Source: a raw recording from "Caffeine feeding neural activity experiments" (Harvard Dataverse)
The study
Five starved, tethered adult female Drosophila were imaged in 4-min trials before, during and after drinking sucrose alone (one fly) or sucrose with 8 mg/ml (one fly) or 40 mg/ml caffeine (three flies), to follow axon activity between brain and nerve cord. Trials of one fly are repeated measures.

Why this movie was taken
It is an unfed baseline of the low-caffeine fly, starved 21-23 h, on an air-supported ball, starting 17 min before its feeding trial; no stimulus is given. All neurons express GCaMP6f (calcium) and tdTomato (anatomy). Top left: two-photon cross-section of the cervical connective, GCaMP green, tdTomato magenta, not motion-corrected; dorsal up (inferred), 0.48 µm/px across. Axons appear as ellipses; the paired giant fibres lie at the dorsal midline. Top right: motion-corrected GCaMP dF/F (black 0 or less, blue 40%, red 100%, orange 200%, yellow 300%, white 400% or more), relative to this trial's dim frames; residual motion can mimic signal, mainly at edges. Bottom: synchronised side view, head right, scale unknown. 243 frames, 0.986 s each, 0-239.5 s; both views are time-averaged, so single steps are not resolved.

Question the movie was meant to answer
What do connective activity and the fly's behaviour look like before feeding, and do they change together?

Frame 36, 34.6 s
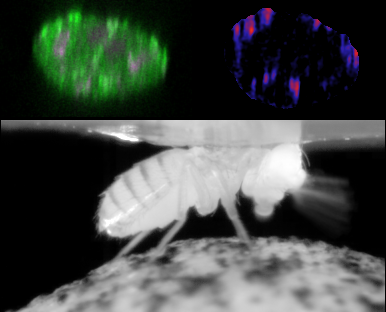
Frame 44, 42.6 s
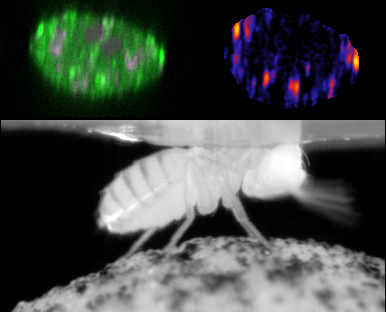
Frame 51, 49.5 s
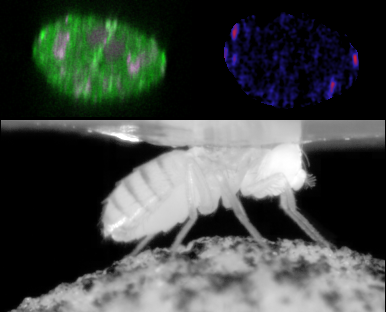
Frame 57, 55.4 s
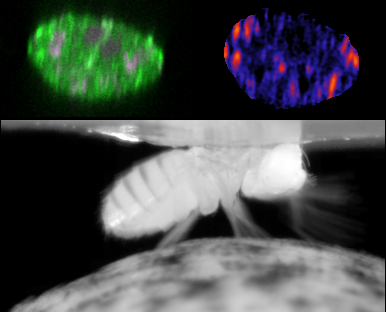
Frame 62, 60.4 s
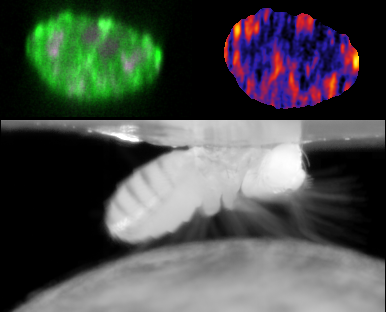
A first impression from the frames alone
Ventral clusters are weak when the proboscis is far out and strong when it is in, within the same grooming bout. In the frames, the proboscis reaches furthest near 38.6, 70-71, 76-77, 85 and 127-128 s, with ventral clusters weak or falling. The clusters then reach about 100-200% near 42.6, 73.2, 80.2 and 87 s with the proboscis retracted, while the forelegs sweep throughout. The dip and recovery at 77-80 s argue against simple slow build-up. My inference is that the bout alternates between two actions, such as proboscis cleaning and leg rubbing, or that extension and the action driving these axons exclude each other. A similar medial-ventral pair is known in head grooming in other flies, matched here by position only.

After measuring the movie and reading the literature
Grooming-axon dip with mouthpart out: largely optical, confounded
In one trial of one fly, two spots of neck nerve fibres light up during front-leg grooming and look weaker when the mouthpart is out, but five of seven such moments are simply the start of a bout, the image also dims in all seven, and only a small, method-dependent part of the dip survives correction.

First, what could not be tested. No other movie opened (0 of 5) combines this ventral activation with a moving proboscis; leg rubbing and head cleaning cannot be separated at one frame per second; and the physical cause of the dimming was not measured. Everything below concerns one trial of one fly, four grooming bouts.

When this fly lifts and sweeps its forelegs, two ventral patches in the neck connective light up, from near zero to about 100% dF/F in the strongest frames. That part is sound: local tdTomato stays near 1.0 while green doubles. Medial-ventral head-grooming axons are already described (PMC9605690); the match is by position only.

The patches do look weaker with the proboscis out: 0.39 against 0.69, r = -0.55, negative in 3 of 4 bouts. But 5 of 7 extension events include a bout's first frame, when the signal has not yet risen. Of the 2 mid-bout events, one dips (0.97 to 0.53) and one, which the first reader listed as weak, rises (0.21 to 0.35).

tdTomato, which does not report calcium, falls to 0.72-0.88 in 7 of 7 events. The source method registers on tdTomato but takes dF/F from GCaMP alone, so this dimming enters the map. Dividing by local tdTomato nearly abolishes the mid-bout dip, and without each bout's first frame the correlation is -0.08, against -0.37 uncorrected.

That correction has limits. Red falls more steeply than background green, so the ratio overcorrects. Dividing by background green instead leaves about half of the dip and r = -0.27. Leaving out the fourth bout leaves -0.38 to -0.60. Dimming is also not caused by extension alone: 9 near-standing frames with a bright proboscis box have normal tdTomato, and 4 of 17 proboscis-in frames are dim. So I claim that onset timing and dimming account for much of the effect, not that no suppression exists. Strict exclusion is contradicted: with the proboscis out, the corrected signal is still 0.72-0.98 in frames 79 and 131.

Averaging and excerpting matter. Each frame averages 16 scans, and the displayed map clips negative values to black, which hides the global dimming behind an apparently selective loss; within-second motion is also averaged into both colours. The source paper reports walking fluctuations and caffeine waves in the passages read, not this. What would be left as new is a small residual in one trial, reversed in one of two mid-bout events. It scores low.

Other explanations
A. Modest real suppression of these axons during extension: about 15%. For: 3 of 4 bouts; residual after background-green correction. Against: bout 4 reversed; mid-bout extension leaves the corrected signal at 0.72-0.98 (frames 79, 131). Strict mutual exclusion is contradicted by those frames.
B. Alternation of proboscis/head cleaning with leg rubbing: about 10%. Against: strong signal in broad raised sweeps (75-77, 81-82), weak (0.22) in the narrow, rubbing-like frames 128 and 132; sweep brightness predicts cluster strength poorly (per-bout -0.38 to +0.19). Needs the full-rate video; cannot be run here.
C. Bout-onset kinetics alone: about 5%. An exponential sweep kernel leaves partial r -0.32 to -0.36 for dF/F and -0.10 to -0.17 for the local ratio, so it does not explain the displayed 78-80 dip.
D. Whole cluster signal is motion: rejected; green roughly doubles while local tdTomato is about 1.0.
E. GCaMP bleed-through into red: unlikely; in walking green is 1.35 and red 1.01 of rest.

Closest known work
PMC9605690 (opened; passages) is nearest: head-grooming descending neurons lie mainly in the ventral connective, including lateral and medial-ventral pairs, and encode head grooming rather than front-leg rubbing. Same: position and grooming link (position only, identity untested). Differs: brain-only driver, GCaMP6s, no proboscis dependence in the passages read.
PMC10076225 (opened; passages): ascending types for eye grooming and for trains of proboscis extension, the latter ramping up with extensions.
PMC9411199 (source; opened in part).
PMC7318612, PMC12214772 (not opened; abstract openings): motion confounds two-photon fluorescence and can be corrected.
Left as new: only an unproven, small proboscis-related residual in one trial.

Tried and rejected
Rigid alignment with local peak search: left-cluster tdTomato was contaminated by a neighbouring bright patch; its cluster/whole-section contrast still gave r = -0.50, which is against my reading. Replaced by red-channel optic flow, then by background-green and double normalisation (r -0.18 trimmed). Circular-shift p near 0 for dF/F and for the first (rigid) ratio: not used, since the dorsolateral and edge clusters pass too and onset is not controlled. Lags: strongest at 0 for dF/F (-0.55), at -1 for the rigid ratio (-0.51). Robustness: a second proboscis box gives trimmed ratio r -0.04; sweep thresholds 5, 12, 20 give trimmed -0.18, +0.06, -0.05 (dF/F -0.39, -0.32, -0.43). Untrimmed ratio stays -0.26 to -0.54. Boxes in other flies were uninformative. Searches found nothing closer.

